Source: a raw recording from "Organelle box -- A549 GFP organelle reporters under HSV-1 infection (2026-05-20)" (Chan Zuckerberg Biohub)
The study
Live human A549 lung adenocarcinoma cells, each well carrying one GFP-tagged organelle marker, were left uninfected or given mCherry-tagged herpes simplex virus 1 (HSV-1) at MOI 3 and imaged by spinning-disk confocal. The archive's collection covers several organelle markers.

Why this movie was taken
It is one of 16 fields from infected well C5 with the RAB11A marker; 9 fields from well D5 are the uninfected control. Nobody chose it for what it shows. Top left: GFP-RAB11A (recycling endosomes), maximum projection that may not span the whole cell depth. Top right: label-free phase, one plane, reconstructed from brightfield. Bottom left: viral mCherry, which fills infected cells, one plane. Bottom right: Hoechst (DNA), one plane. There are 8 frames, at 0, 3, 6, 9, 12, 15, 18 and 21 h after virus addition; 0.349 µm per pixel. Cells can move, divide or detach unseen between frames. Fluorescence is shown at fixed contrast with gamma 0.7, and the brightest parts can saturate. Bleaching, drift and focus are uncorrected. Fields of one well may overlap and are not independent replicates.

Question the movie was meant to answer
Do the RAB11A signal, cell shape, viral mCherry and DNA stain change over 21 h after virus addition, and if so when and in which cells?

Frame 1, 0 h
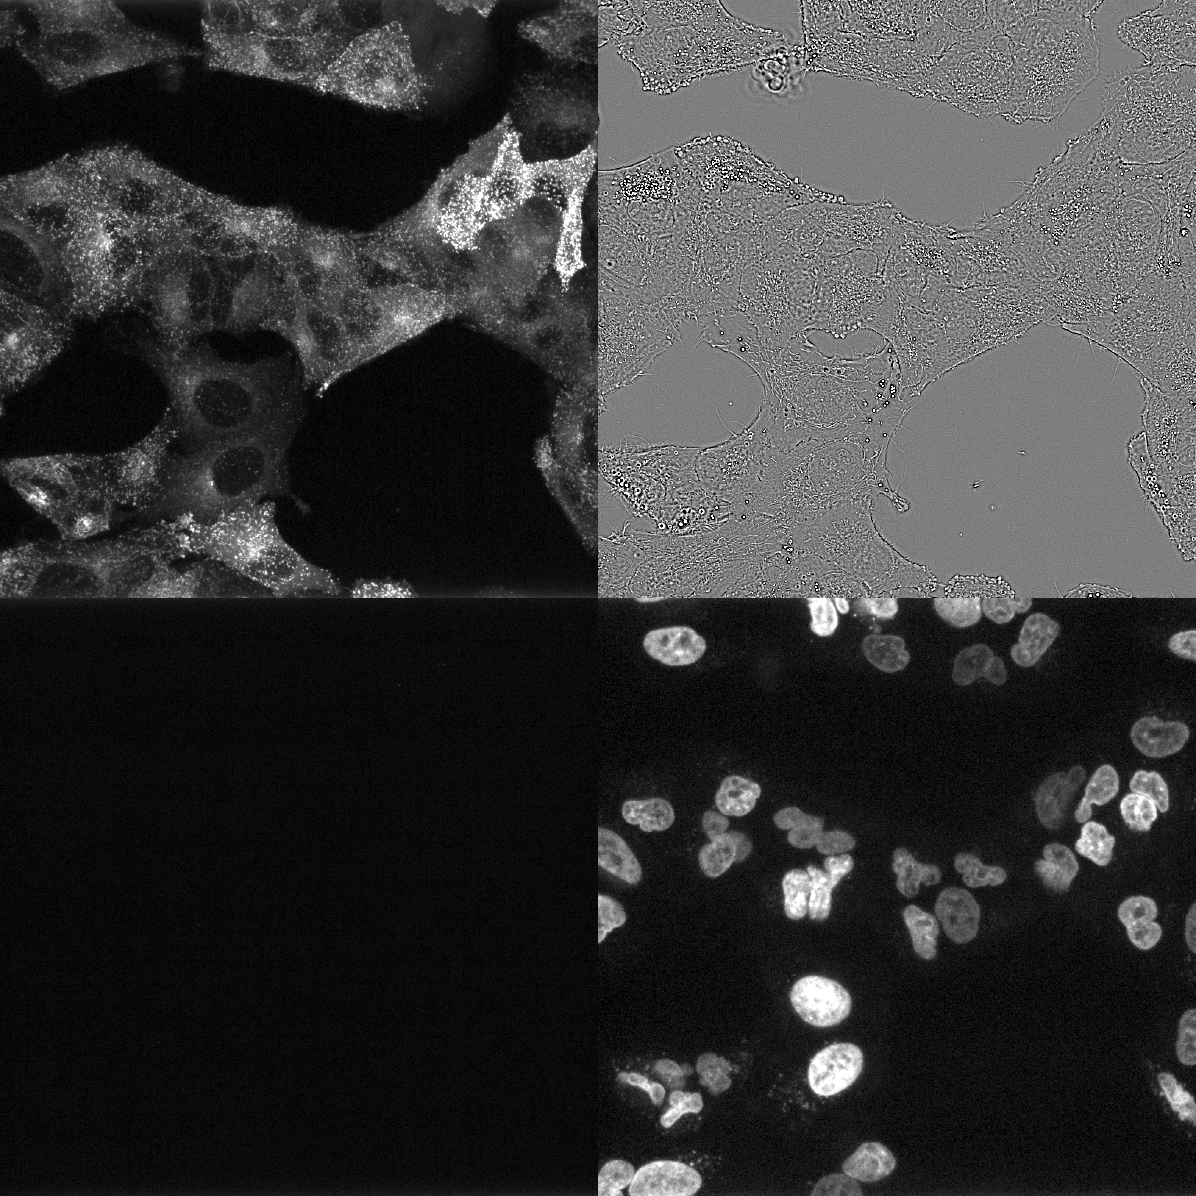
These A549 cells are lung-derived epithelial tumour cells, and RAB11A is the small GTPase that marks their recycling endosomes. In its GTP-bound form it sits on vesicle membranes and recruits motors and tethers that return internalised receptors and membrane to the surface, often through a compartment near the centrosome. HSV-1 delivers its DNA to the nucleus, expresses genes in waves, replicates there, then takes its final envelope from cytoplasmic membranes. Other work implicates endocytic and trans-Golgi membranes in that step, so the recycling system could be diverted or disrupted.

At 0 h the cells look uninfected: no viral mCherry is detectable, as expected before viral genes are expressed. The cells are flat, spread and joined into bands around open gaps. RAB11A lies on many scattered puncta, denser beside the nucleus in some cells, consistent with a pericentrosomal recycling compartment. Its level varies widely: a few cells are very bright, while two neighbours with large, smooth oval nuclei show mostly diffuse signal, probably reflecting different expression or more cytosolic protein. Many other nuclei are already lobed or clustered, and Hoechst intensity differs between cells, so neither irregular nuclei nor uneven DNA staining can later be taken alone as a viral effect.

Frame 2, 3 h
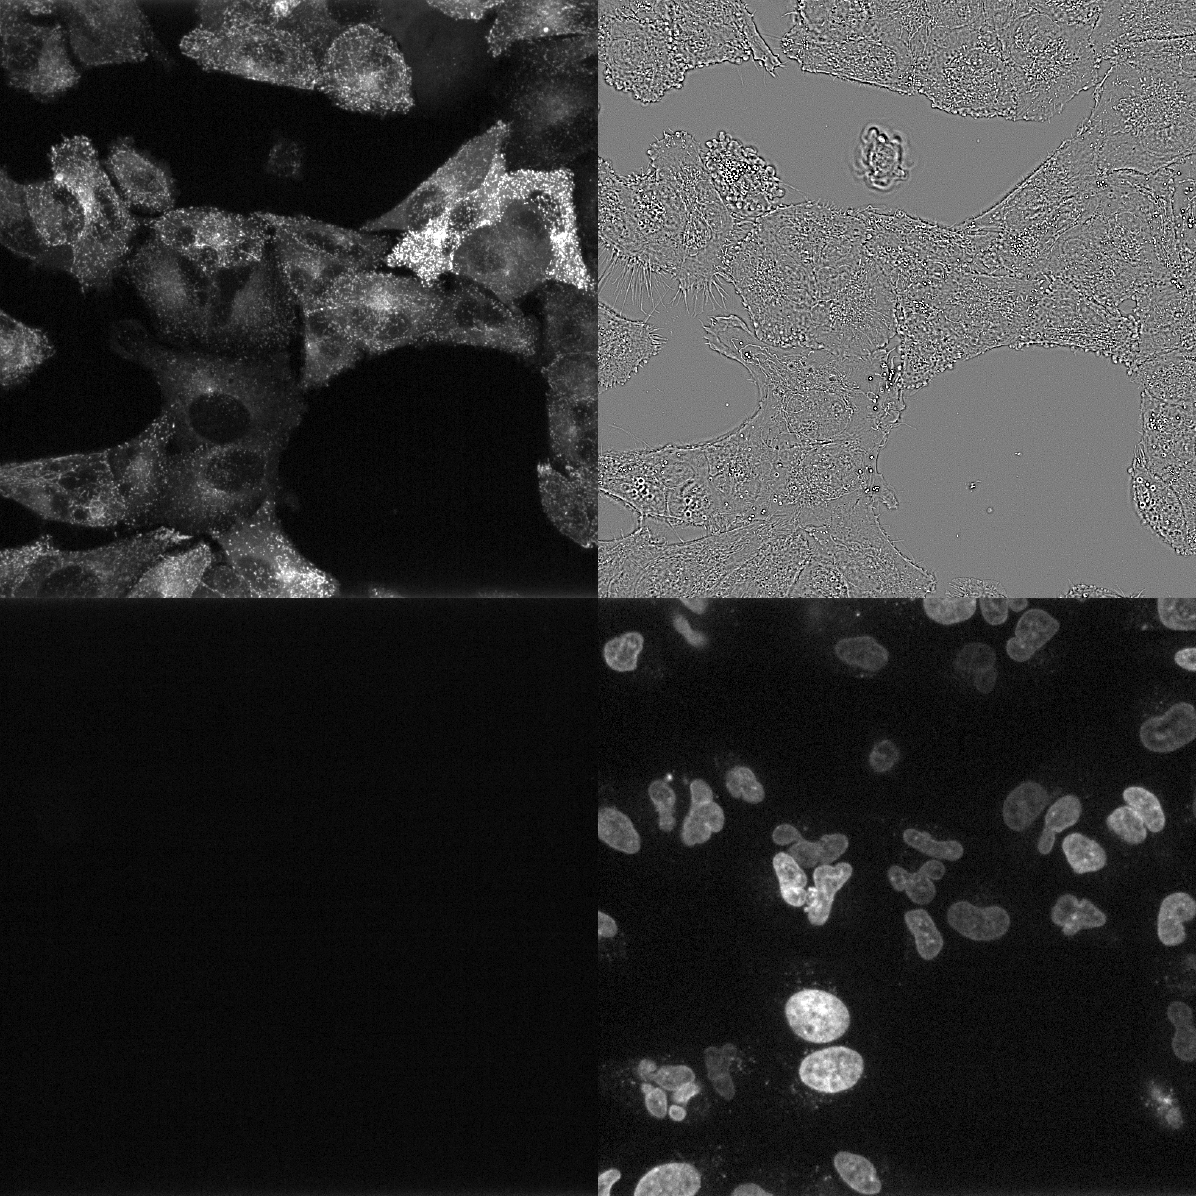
The cells are still in a phase with no detectable viral expression: mCherry remains at background at 3 h. This does not show that virus has failed to enter. In other HSV-1 infections, capsids reach the nucleus and the first genes switch on within these hours, but a fluorescent product needs time to accumulate and mature.

Meanwhile the epithelial sheet is remodelling. Cells at its left end have pulled apart, one leaving fine straight retraction fibres where its edge withdrew and a neighbour becoming compact and granular, while the small gap above the two smooth-nucleus cells has closed. Ordinary migration and contractility could explain this. A rounded cell with a small, dim nucleus now lies in the open gap; it may be the rounded body seen nearby at 0 h.

RAB11A remains mostly punctate, with no shared redistribution. Hoechst is dimmer in most nuclei, including the two large smooth ones, but bleaching or focus could cause that without DNA loss.

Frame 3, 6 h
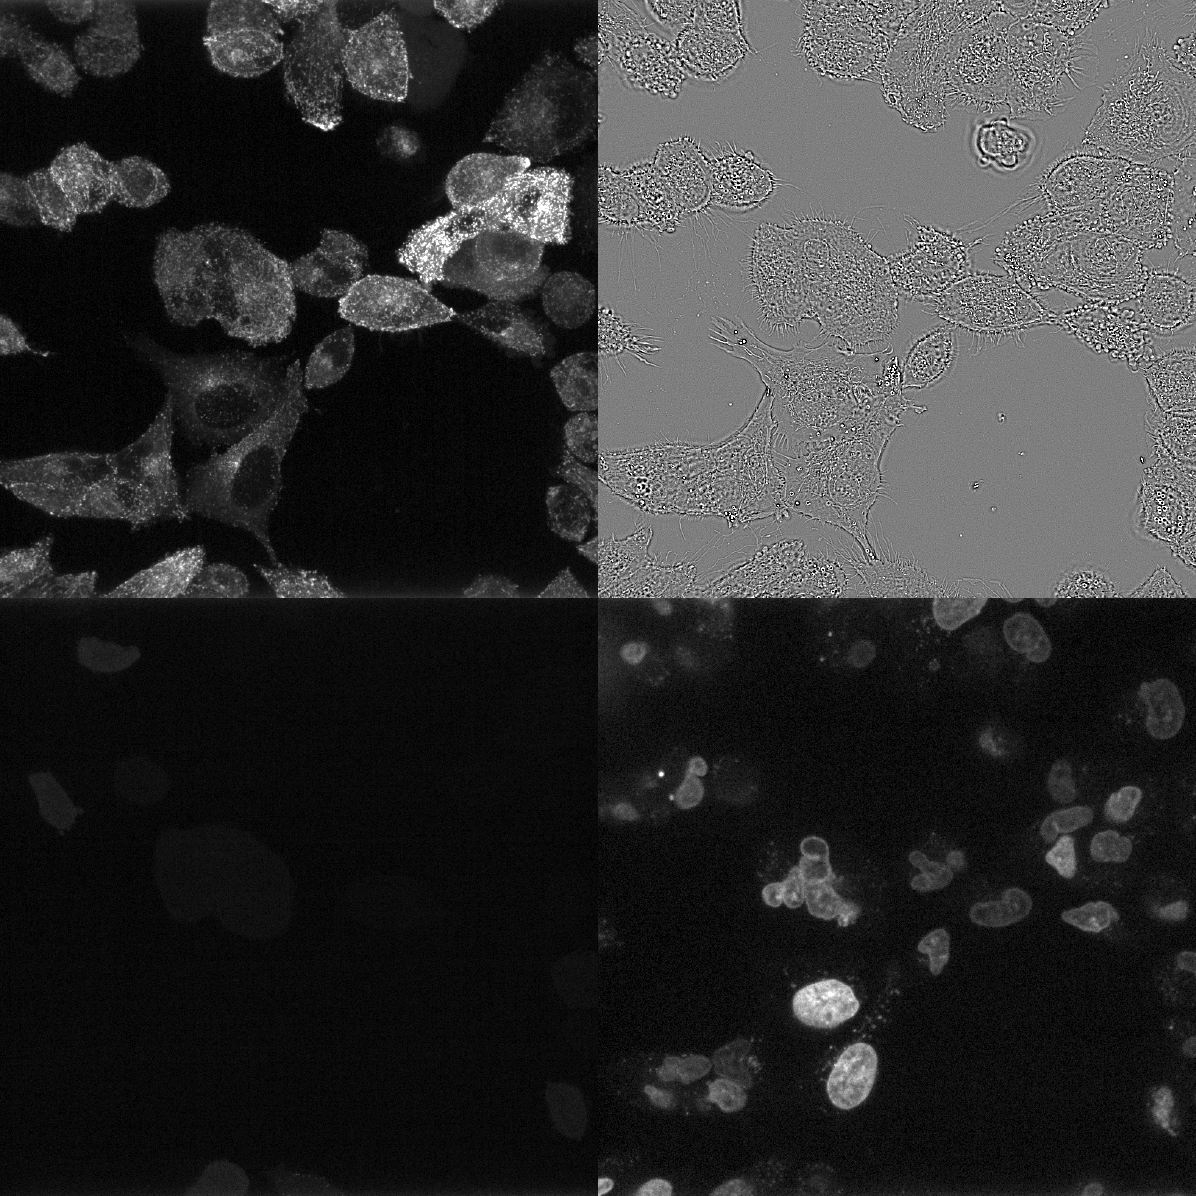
Viral gene expression has now become detectable: faint mCherry fills several cells, including the large multinucleate mass, a slender cell at the left and others near the edges. Their unequal signals suggest that infection is not synchronous.

At the same time, the epithelial sheet is breaking up. Many cells shrink to compact or spindle shapes and lose broad contacts, leaving retraction fibres. Uninfected fields of this experiment keep or extend their coverage over the same hours, so the contraction goes with infection, probably as an early cytopathic loss of adhesion and change in actin tension. Some contracted cells lack detectable mCherry, so rounding can precede the visible reporter. The two smooth-nucleus cells stay spread, with no detectable mCherry and bright Hoechst; the cluster of dimmer nuclei at lower left also stays spread.

mCherry spans the multinucleate mass evenly, suggesting shared cytoplasm. At 3 h a sharp border here separated a RAB11A-rich cell with dim nuclei from RAB11A-poor cytoplasm with bright nuclei; that border has gone and the nuclei now stain alike. Fusion is therefore likely, although the lower part may already have been multinucleate and cells could have rearranged unseen. The bright RAB11A cluster of the upper cell is lost, but two broad RAB11A pools still flank the nuclei, so the recycling compartment is only partly dispersed. RAB11A puncta persist elsewhere.

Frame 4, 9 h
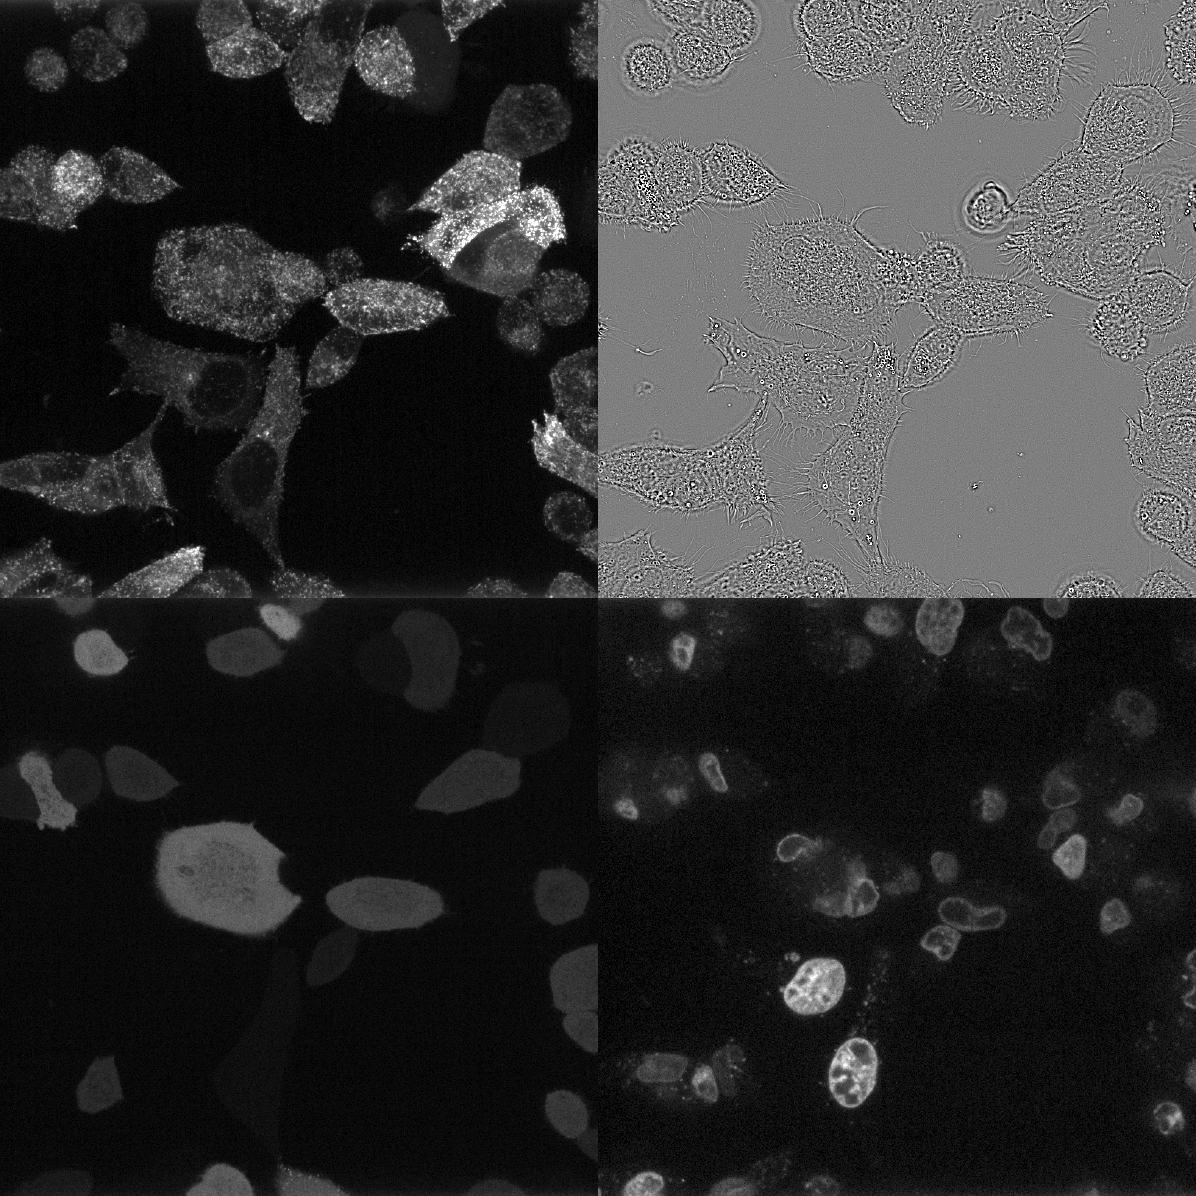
Infection has moved into strong viral gene expression in many cells: mCherry rises steeply in the multinucleate mass and the spindle-shaped cell beside it, and appears in many others, still unevenly. Nuclei are being reorganised too. Both large smooth nuclei now show dark Hoechst-poor areas, with DNA pushed into strands and against the rim, and several other nuclei look like rims. Growing viral replication compartments that displace host chromatin are the likely cause; in other HSV-1-infected cells, compartment growth and chromatin displacement happen together [PMC6832731]. The upper smooth-nucleus cell still lacks detectable mCherry and the lower is only faint, so nuclear change can precede obvious reporter signal.

The lower cell elongates and loses diffuse perinuclear RAB11A, keeping puncta near one nuclear end. In the mass, the two RAB11A pools beside the nuclei have dispersed into scattered puncta, and the spindle cell also stays punctate, so strong expression has rearranged the compartment without abolishing it.

mCherry stops sharply at a small neighbour indenting the mass, arguing against their fusion. In the lower-left cluster, mCherry fills only one small cell, so its neighbours remain separate and not yet visibly infected.

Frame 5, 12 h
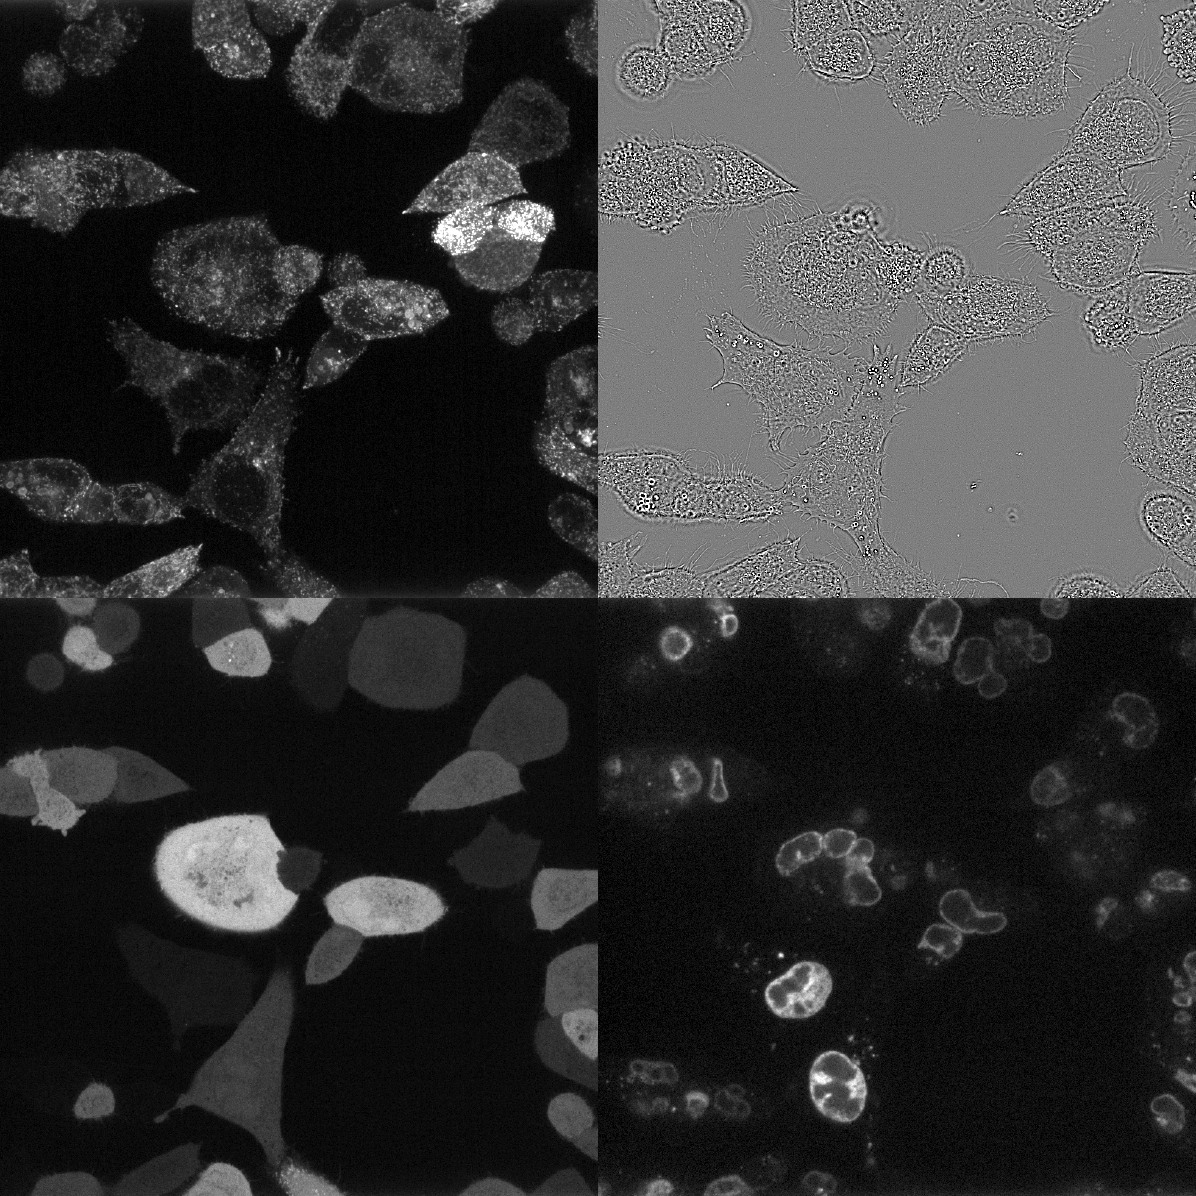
Viral expression now reaches most cells, but at unequal levels. The multinucleate mass and spindle cell brighten strongly, and mCherry becomes slightly enriched over their nuclei while organelle-like areas exclude it. The upper smooth-nucleus cell finally shows faint mCherry, confirming that its nuclear change came first. In both smooth nuclei, the small Hoechst-poor areas have given way to larger ones, covering about a third of the upper nucleus and half of the lower, probably as viral replication compartments merge and push host chromatin to the rim. The mass's nuclei also appear as rims.

Two cells near the top have probably fused. At 9 h, a punctate RAB11A-rich cell indented an mCherry-brighter, RAB11A-poor crescent; now one outline covers both areas, with mCherry even, RAB11A intermediate throughout, and several nuclei. HSV-1 glycoproteins can drive such fusion, though the 3 h gap leaves cell rearrangement possible.

RAB11A has begun to condense in some cells: coarser spots in the spindle cell, a cluster beside the nucleus in the small cell below it, and a compact bright mass in a cell at the right edge. It stays mostly finely scattered in the multinucleate mass, so the compartment's response is not uniform. The brightest RAB11A cells have contracted, which could concentrate their signal without new protein.

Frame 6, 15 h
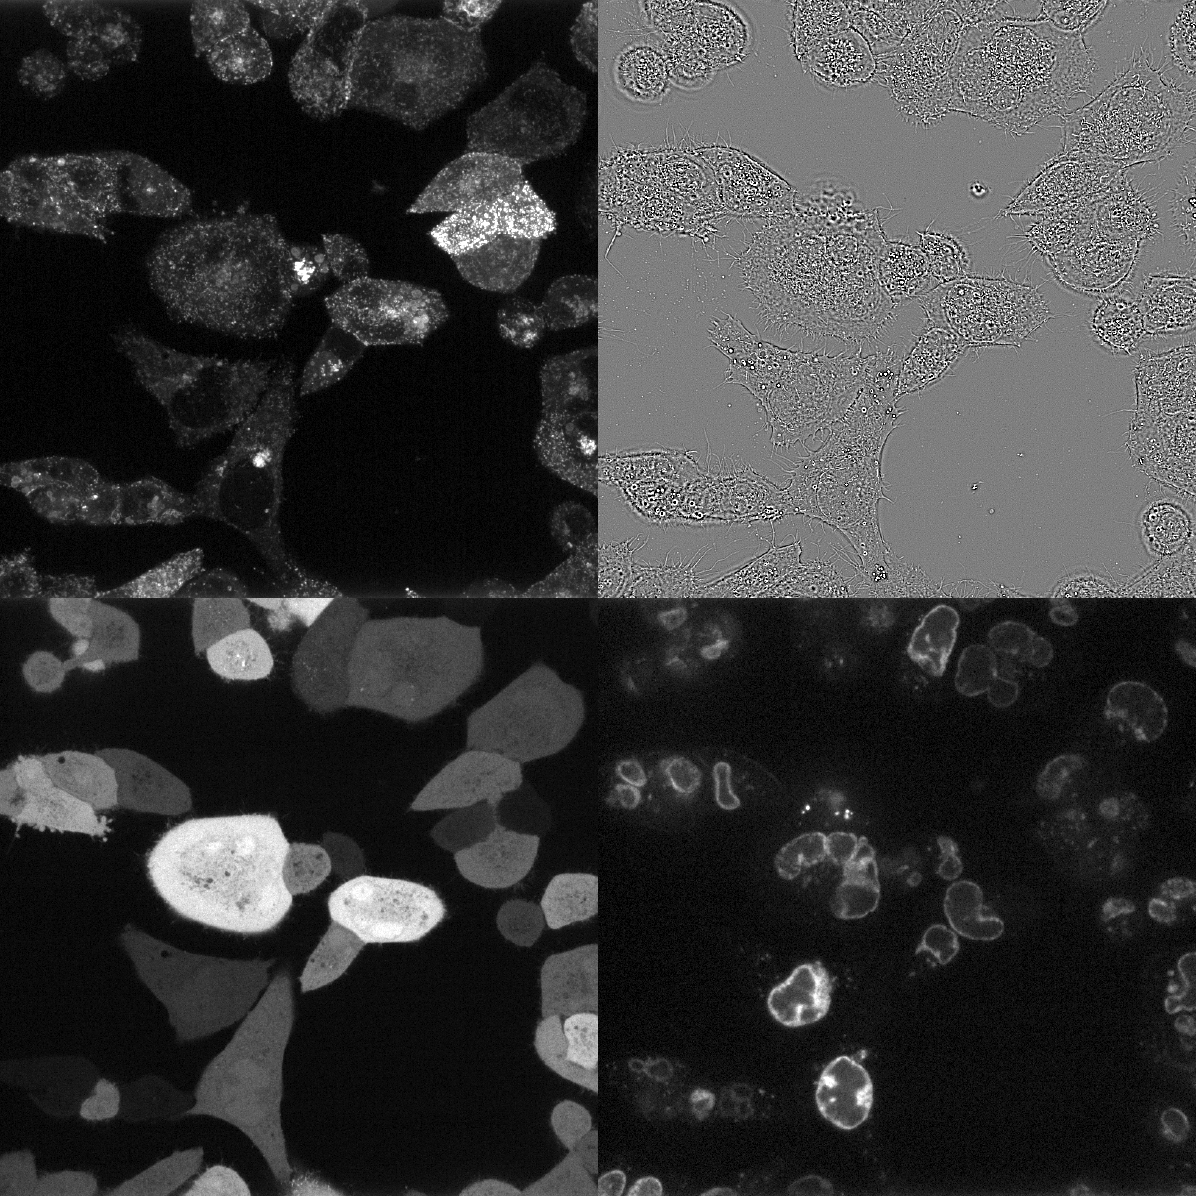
Infected cells keep accumulating viral product, and late starters are catching up. The mass and spindle cell are near saturation, with mCherry now clearly enriched over their nuclei. The small cell indenting the mass brightens but keeps a sharp border, so those two remain unfused. Faint mCherry also appears in the bright RAB11A pair and in formerly negative cells at lower left. In both smooth nuclei, Hoechst-poor areas grow further, to about half of the upper and 60% of the lower, leaving host DNA as a rim with clumps, consistent with further growth of replication compartments.

RAB11A clustering spreads to more cells, including the lower smooth-nucleus cell, beside its nucleus, and the small indenting cell. Uninfected cells keep looser perinuclear pools with few such compact clusters, so condensation goes with infection. Membranes may be collecting near the centrosome, at assembly sites or in degradative bodies; this marker cannot distinguish them. The mass stays finely scattered despite far stronger mCherry, so clustering does not simply follow reporter level.

A rounded mCherry-negative body that had come to rest on the mass, probably the one that lay in the gap earlier, has broken into granular fragments with compact Hoechst-bright specks, as in a dying cell. Elsewhere rounding is not one-way: the upper-right cell and the probable fused cell at the top have spread again.

